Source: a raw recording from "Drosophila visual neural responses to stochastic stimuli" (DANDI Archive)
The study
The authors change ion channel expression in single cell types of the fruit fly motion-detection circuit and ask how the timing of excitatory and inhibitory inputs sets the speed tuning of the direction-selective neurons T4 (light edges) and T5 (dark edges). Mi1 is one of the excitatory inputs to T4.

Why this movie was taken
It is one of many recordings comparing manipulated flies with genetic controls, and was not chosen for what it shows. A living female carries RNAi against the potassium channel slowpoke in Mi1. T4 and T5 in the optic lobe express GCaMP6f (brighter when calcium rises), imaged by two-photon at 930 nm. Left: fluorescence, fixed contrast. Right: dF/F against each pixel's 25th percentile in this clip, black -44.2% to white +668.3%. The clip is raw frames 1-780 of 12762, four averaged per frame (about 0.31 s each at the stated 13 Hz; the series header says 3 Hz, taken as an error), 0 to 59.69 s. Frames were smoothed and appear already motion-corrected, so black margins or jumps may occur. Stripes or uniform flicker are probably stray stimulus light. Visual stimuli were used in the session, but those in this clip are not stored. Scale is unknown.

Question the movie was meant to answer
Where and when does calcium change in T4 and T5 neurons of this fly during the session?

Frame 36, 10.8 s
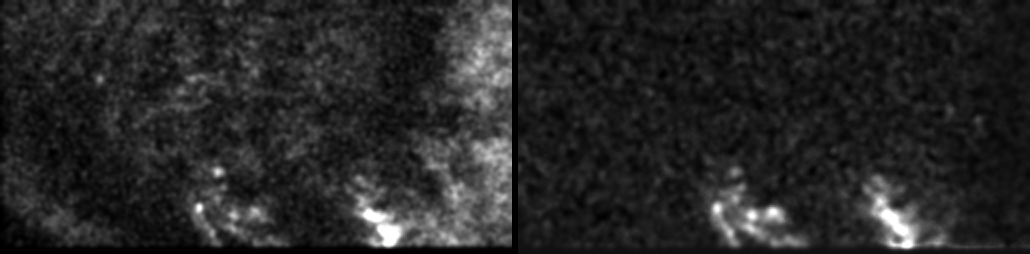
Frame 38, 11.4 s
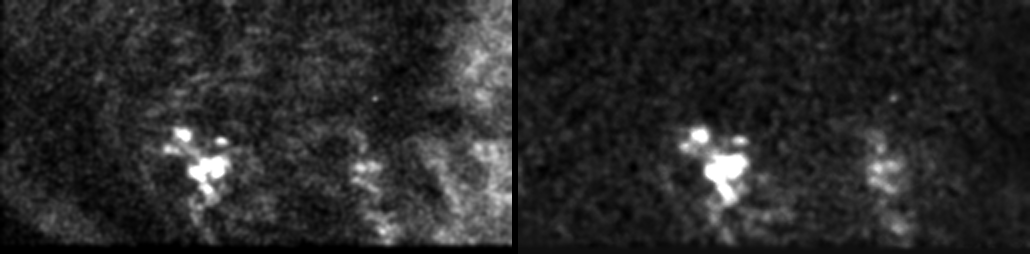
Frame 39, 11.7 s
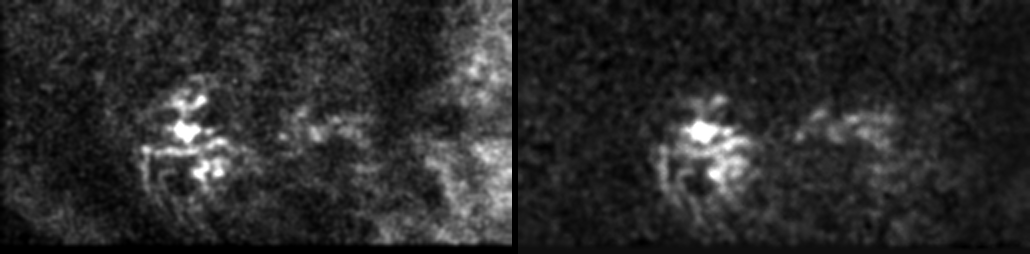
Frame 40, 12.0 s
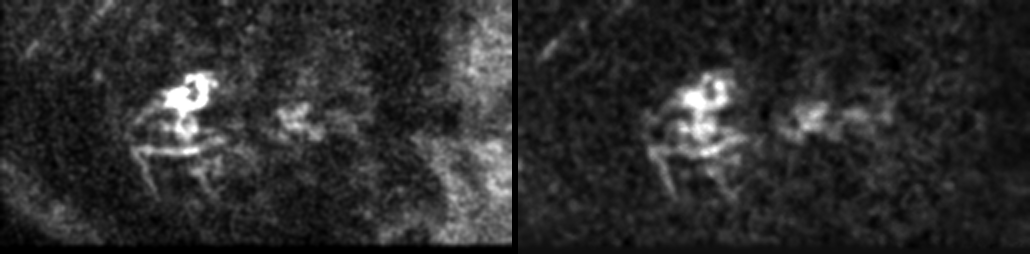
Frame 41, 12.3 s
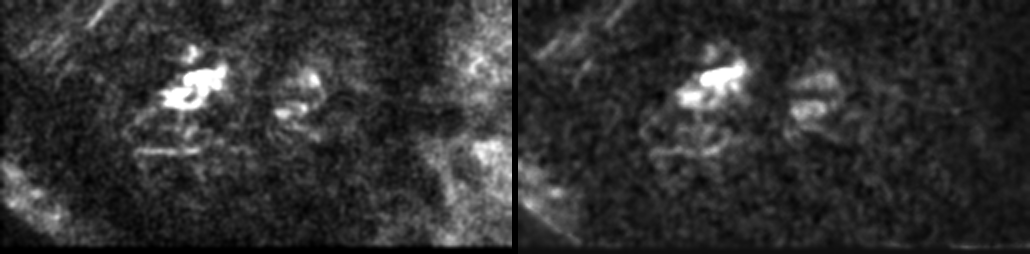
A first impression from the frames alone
Opposite sweeps use separate lanes in the deeper cluster, but the partner lanes overlap at mid-depth. Frames: at mid-depth the deeper cluster of the first sweep (11.4-12.3 s) lies clearly farther from the dense tissue than the deeper cluster of the third sweep (34.2-34.8 s). The partner cluster does not separate as cleanly. It starts next to the dense tissue, but by 12.0-12.3 s it lies close to where the reverse sweep lights up at 34.5 s. The second sweep (23.7 s) also shows a slanting partner band spanning this zone. This weakens the summary's claim that the reverse sweep ran simply between the outer pair. Established: T4/T5 subtypes of opposite preference end in adjacent lobula plate layers. Inference: if the outer pair were layers 1 and 4 and the inner pair layers 2 and 3, diagonal motion and its reverse would give this arrangement. The overlap could then be a curved layer, out-of-plane mixing, or cells responding to both directions.

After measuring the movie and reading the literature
One patch answers opposite sweeps in one fly
In one fly, two strong waves of calcium running in opposite directions across the motion-sensing layers used separate strips on one side, but one small patch on the other side lit up in both; the likely but untested reason is that the motion ran across, not along, the direction those cells prefer.

T4 and T5 terminals fill four lobula plate layers, each preferring one direction of motion. This clip shows five travelling calcium sweeps: S1, S2 and S5 run up the image, S3 and S4 down it.

What cannot be tested comes first. Stimulus directions, layer markers and a z-stack are missing, so the cause is inferred. One test I could run weakens the finding: the overlap patch answers S1 and S3 about equally (DI -0.19) but the weaker pair S2 and S4 unequally (DI -0.47). Near-equality thus holds in 1 of 2 opposite pairs.

What is seen: after registration, deeper lanes of S1 and S3 lie about 35-70 px apart, while displacement never exceeded 5.4 px. Only 1% of active upper-row pixels there are poorly selective. In the partner half the lower rows separate too, but a patch at about x 280-325, y 55-130 lights in both sweeps: 86% overlap, 94% of pixels with |DI| below 0.33. Fine structure matches between sweeps (r 0.82; 0.74 with baseline removed). Saturation, maximum projection and frame averaging do not explain it.

The partner lane does not bend inward: in S1 and S2 the outer lane continues beside the patch and is silent in S3. A curved layer is rejected; the patch is an extra response in the inner partner lane.

Of four other flies with matching timing, all four separate the deeper lanes, but none has a clear patch: one hints at it, one lacks it, two have too little partner signal. A knockdown effect is therefore unsupported.

My explanation, about even odds, is that motion ran along the axis of the deeper pair, perhaps layers 1 and 2, and across that of the partner pair, perhaps 3 and 4. Somata on the right in three movies and published anatomy suggest this order. A broadly tuned cell crossed at right angles answers both senses alike. Deeper responses exceed partner ones in 10 of 10 S1 and S3 sweeps, but in only 16 of 20 overall and 2 of 5 for S4; moving a border makes it 9 of 10. Diagonal motion, intermixed cells and axial mixing remain open.

The nearest opened paper, PMC5047565, shows diagonal motion recruiting two layers; local departures from cardinal tuning are also published. What is left as new is one patch, in one fly, in one opposite pair. The source paper could not be opened. Edges in eight directions with a z-stack would decide.

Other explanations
1. Diagonal motion and its reverse, outer pair layers 1/4 and inner pair 2/3 (the first reader's). Predicts the lane pairs and tolerates strong partner lanes in S4. Strict reversal does not predict the S1/S3 patch. About 22%; a slightly oblique stimulus merges with the best explanation.
2. Intermixed cells of different tuning, or of T4 and T5, in one layer. For: two subgroups are published for layers A and B, and the S1/S3 and S2/S4 pairs differ, as light and dark edges might (untested). Against: high-pass r = 0.82 points to the same structures at this resolution; layer C had one class. About 15%.
3. Axial mixing of neighbouring layers: fine structure matches between sweeps with baseline partialled out, but not excluded without a z-stack. About 10%.
4. Curved layer: about 2%; the outer lane continues beside the patch.
5. Displacement, display, saturation, maximum projection or frame averaging: about 1%. Averaging four raw frames cannot mix S1 and S3, which lie over 20 s apart, but it can hide faster order within a sweep.
6. Slowpoke RNAi in Mi1: unsupported; a clear patch in 1 of 3 knockdown flies, and no comparable control with enough partner signal.

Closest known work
Nearest: PMC5047565 (opened), two-photon maps of T4/T5 terminals. Same: one motion direction recruits parts of two layers, and response regions to different directions partly overlap. Different: gratings of known direction; overlap of a diagonal with non-component directions was rare (3.0-5.6%); opposite sweeps in one layer were not compared in the parts I read. Left as new: one patch in one fly lit about equally by one opposite pair.
- PMC8769539 (opened): GCaMP6f in T4/T5 terminals; tuning varies gradually, two diagonal subgroups each in layers A and B. No patch lit by opposite sweeps in the passages read.
- PMC5582866 (opened): layer order; direction selectivity about 0.8 in every layer. Found no test of motion across the axis in the passages read.
- PMC12488493 (opened): T4 preferred directions depart from cardinal across the eye. Electrophysiology and anatomy.
- PMC6797552 (opened): T4 somata in the lobula plate cortex. Anatomy.

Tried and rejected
- Drift as the source of overlap: at most 5.4 px.
- Curved outer lane: persists beside the patch.
- Saturation: patch peaks below clipping.
- Shared baseline brightness: partial r still 0.74.
- Maximum projection: patch-mean traces give the same S1/S3 result.
- General loss of selectivity: left-lane pixels in the same rows are selective.
- General claim that the patch ignores direction: narrowed, since S2/S4 are unequal there.
- First cross-fly test used too low a threshold; replaced by a check. First registration script failed, rewritten in a check.

